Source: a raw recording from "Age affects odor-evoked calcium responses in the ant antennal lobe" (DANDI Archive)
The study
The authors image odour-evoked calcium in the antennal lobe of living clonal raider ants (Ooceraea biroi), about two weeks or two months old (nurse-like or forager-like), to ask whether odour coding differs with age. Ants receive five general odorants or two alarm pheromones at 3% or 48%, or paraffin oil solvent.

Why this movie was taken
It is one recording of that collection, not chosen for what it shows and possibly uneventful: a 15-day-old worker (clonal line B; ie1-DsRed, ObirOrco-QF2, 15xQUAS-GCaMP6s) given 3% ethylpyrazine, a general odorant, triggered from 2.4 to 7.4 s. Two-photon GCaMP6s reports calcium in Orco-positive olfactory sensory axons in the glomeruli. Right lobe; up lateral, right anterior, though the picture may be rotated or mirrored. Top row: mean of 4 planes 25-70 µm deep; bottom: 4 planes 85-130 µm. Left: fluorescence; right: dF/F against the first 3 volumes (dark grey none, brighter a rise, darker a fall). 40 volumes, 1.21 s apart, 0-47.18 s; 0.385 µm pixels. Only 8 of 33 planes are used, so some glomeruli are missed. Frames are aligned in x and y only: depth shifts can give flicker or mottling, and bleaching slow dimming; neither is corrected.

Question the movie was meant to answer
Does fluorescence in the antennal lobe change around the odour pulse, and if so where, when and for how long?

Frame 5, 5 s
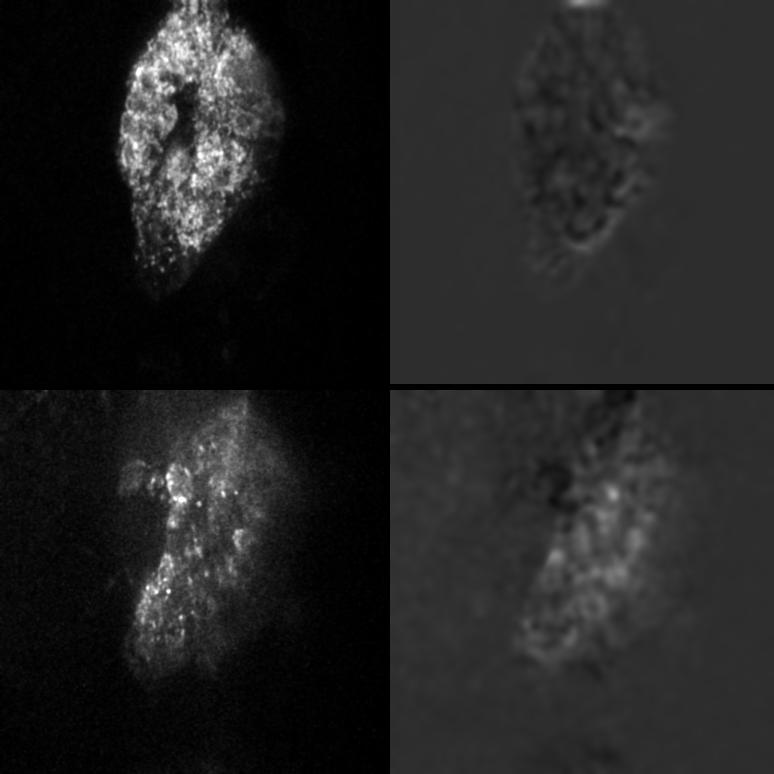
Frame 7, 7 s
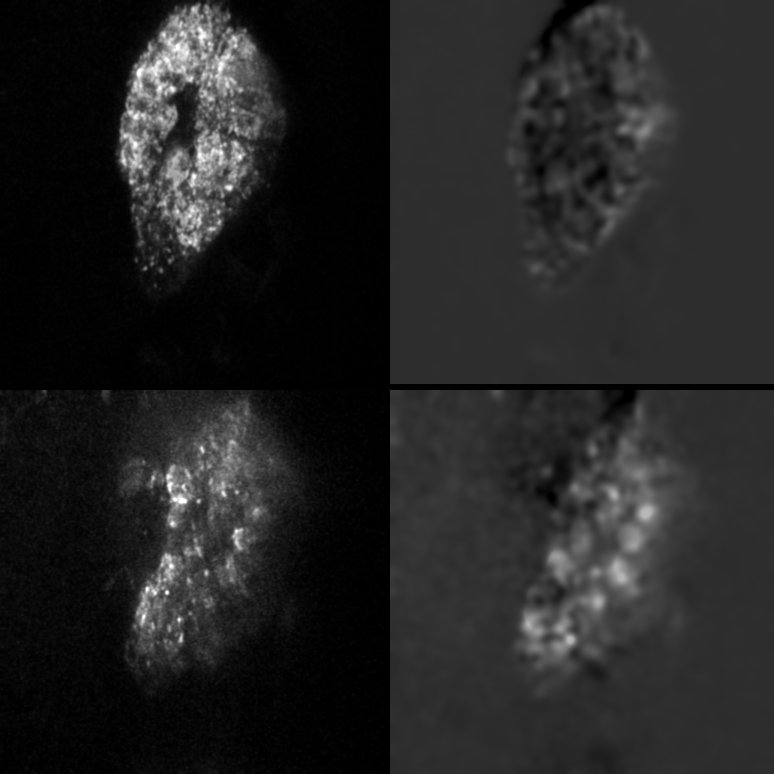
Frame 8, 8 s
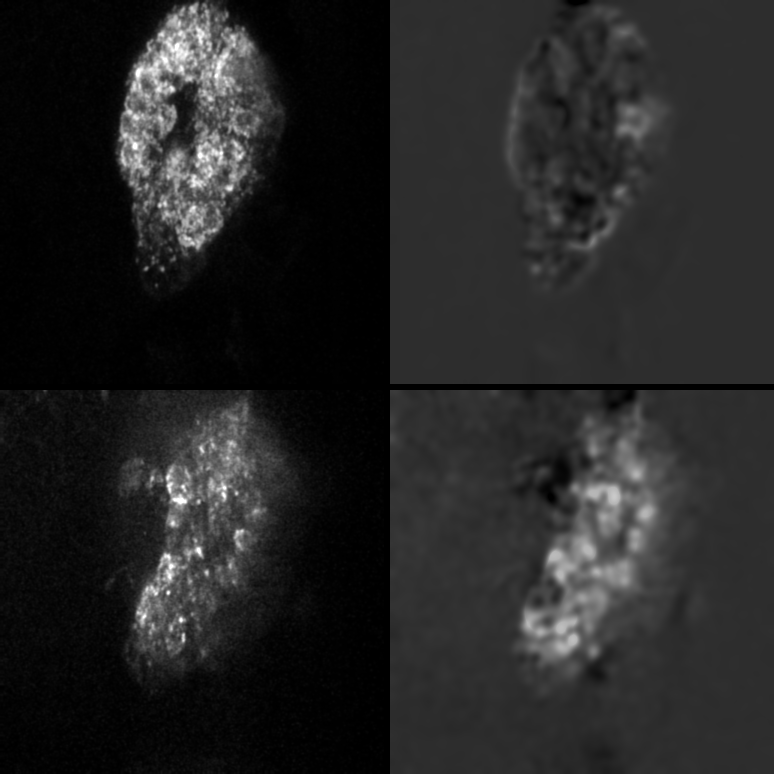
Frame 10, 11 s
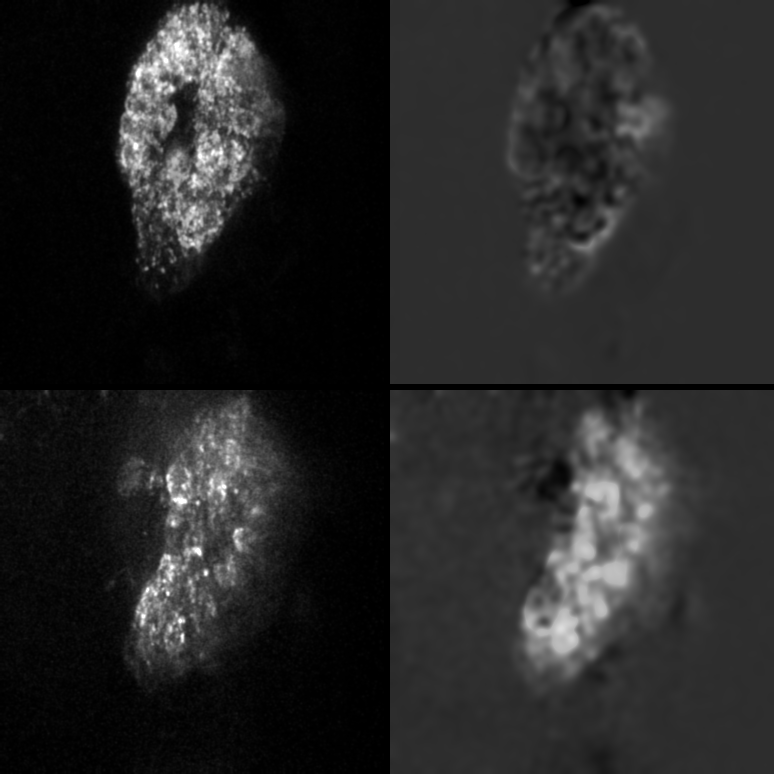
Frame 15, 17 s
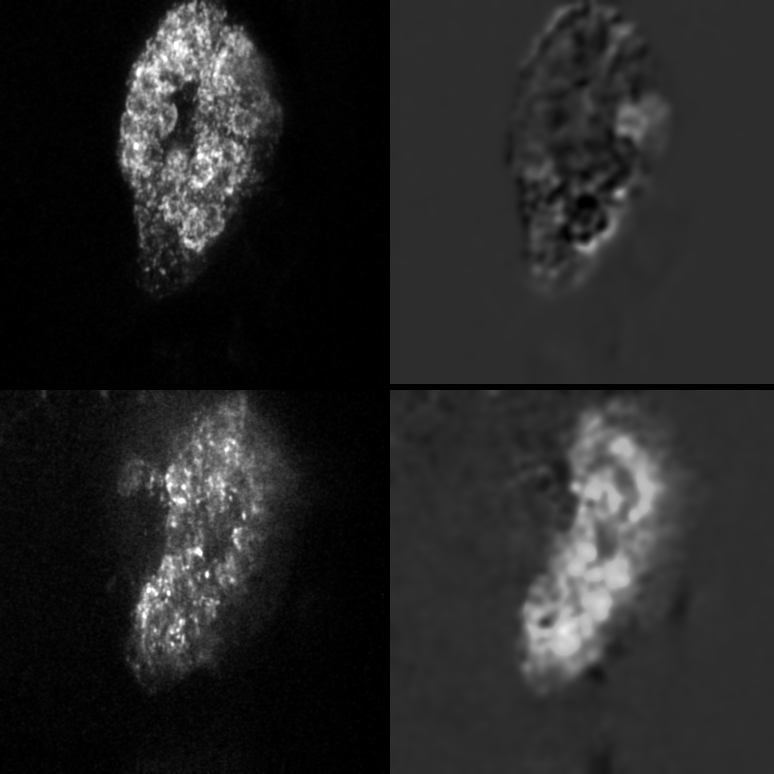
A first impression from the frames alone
One confined site rises during the ethylpyrazine pulse and stays raised about 40 s after it ends. Seen: the site is absent at 4 s, present by 5 s, strong by 7 s, steady to about 20 s and still above its surroundings at 47 s, while most shallow glomeruli stay flat or fall. Established: GCaMP6s decay alone takes about a second or more, not tens of seconds. Inference: lingering odorant, continued receptor firing or slow calcium clearance in one receptor type holds the terminals active. My summary records a similar rise at this site in a second trial of this ant and a weaker one nearby to alarm pheromone, so selectivity is open. Part of the late signal depends on depth, because it halves in one volume at 35 s.

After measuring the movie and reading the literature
Ant smell response outlasts the odour pulse
In both of the two recordings of one ant, a five-second puff of ethylpyrazine made one spot in the upper part of its smell centre brighten and fade only slowly over about 40 seconds, but much of the deeper smell centre was slow too, and whether the odour itself lingered was not measured.

Two decisive controls are missing: no solvent movie was offered and odour at the antenna was not recorded. What can be said is narrower. In 2 of 2 ethylpyrazine trials of one ant, a spot at the front of the upper antennal lobe brightens within the pulse and fades over tens of seconds. In this movie the ring glomerulus is at baseline at 4 s, up 13% at 4.8 s, 29% at 7 s, near 35% to about 20 s and about 15% at 47 s. Early, it exceeds 14 of 14 non-overlapping comparison boxes in both trials.

The late part is weaker evidence. In this movie it exceeds 14 of 14 grid boxes but only equals the most extreme of 837 overlapping ones. In the second trial, 4 of 14 raw boxes match it; after jitter correction none does. The dip at 35 s is depth jitter. The picture averages four planes 15 um apart, without depth alignment, so slow drift could inflate or hide the tail; it does not explain an early rise confined to the same place in both trials.

The same ant given the alarm ketone shows nothing at the exact site and a weak, shorter rise nearby. Two other ethylpyrazine ants show only noisy anterior-edge rises that cannot be matched to this glomerulus. Long persistence is thus established in one of three ants.

The first reader's framing needs correcting. The site is confined only among shallow planes. In frames 14-19, 52% of the deep lobe is up by more than 30% here, and 40% in the second trial, against 2% with the alarm ketone and none in the two other ethylpyrazine ants. The deep area keeps 46% of its level late, the site 43%: the site is early, not unusually persistent. That favours odorant lingering at the antenna over one special receptor. Against this, in the second trial the deep lobe rises well after the site, which a single shared stimulus does not explain simply. Receptor-level slow termination and slow calcium clearance remain open; cause is untested.

The source paper counts ethylpyrazine-responding glomeruli, and by its captions plots time courses only for six others at 48%. The nearest paper I opened reports minutes-long receptor firing in flies and likens it to pyrazine responses; prolonged axonal calcium in flies and slow returns in ant projection neurons are also known. What remains is one ant's example of a known kind, of modest interest.

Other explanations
1) Receptor-level slow termination: about 0.25. For: known in Drosophila, with pyrazines cited among such ligands; different onset times of site and deep area suit receptor-specific kinetics. Against: many receptor types would need it; firing not recorded.
2) Slow calcium clearance or indicator in these axons: about 0.15. For: the small alarm-ketone signal near the site also takes over 10 s to decline. Against: that signal does return to zero; but it is far weaker, so amplitude-dependent clearance is open.
3) Depth drift as the whole explanation: about 0.07 for the site, higher (about 0.2) for the late tail. For: jitter is strong; late site ties the extreme of 837 overlapping boxes; in trial two 4 of 14 raw boxes match it late. Against: early rise beats 14 of 14 boxes in both trials; the alarm trial has similar mottling without it. The deep row's rise hardly changes on correction (52 to 49%), but the correction is learned from shallow planes.
4) Light from the active deep planes: minor to moderate. For: correlation 0.87 with the planes beneath. Against: in trial two the site rises while the deep row is still flat. One region continuing across depth is plausible.
5) Air-flow or solvent: not excluded directly. The paper states each ant first had constant baseline during paraffin oil; the same-ant alarm trial is also against it.

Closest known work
Nearest opened: PMC4735300, Drosophila: some odorants cause receptor-specific firing lasting minutes after a 0.5 s pulse, likened there to pyrazine ligands of Or33a and Or59b. Same: response far outlasts the pulse. Differs: spikes in identified neurons, checks against residual odour, another insect. What is left as new: only that axonal calcium behaves this way for ethylpyrazine in one clonal raider ant.
PMC5960692 (opened), Drosophila: 'on', 'off' and 'prolonged' calcium responses in receptor axons. Same compartment and category; most glomeruli there reach baseline within the 20 s recording, with near-rectangular pulses checked by photoionisation detector.
PMC2841603 (opened), ant Camponotus fellah: projection neurons return over several seconds, some with a prolonged tonic component. Differs: second-order neurons, 1 s pulse, other odours.
PMC3116233 (Montague et al. 2011, 'some supersustained'): not open; known only as the pyrazine source cited in PMC4735300.
PMC11265976 (opened): source, above. Its companion (ref. 18, Hart et al.) was not found and may already show long ethylpyrazine traces.

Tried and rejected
Depth jitter as the whole explanation: fails early, contributes late. Repeated frames, saturation, xy drift: negligible. A single decay rate: fits range from 16 s plus plateau to 120 s. Matching the glomerulus across ants: poor (registration correlation 0.63). A specially persistent single glomerulus: rejected, because the deep lobe has the same late/peak ratio. A common time course for all responding glomeruli: also not supported, since deep onset lags in trial two. Literature search for ant response duration: only C. fellah.

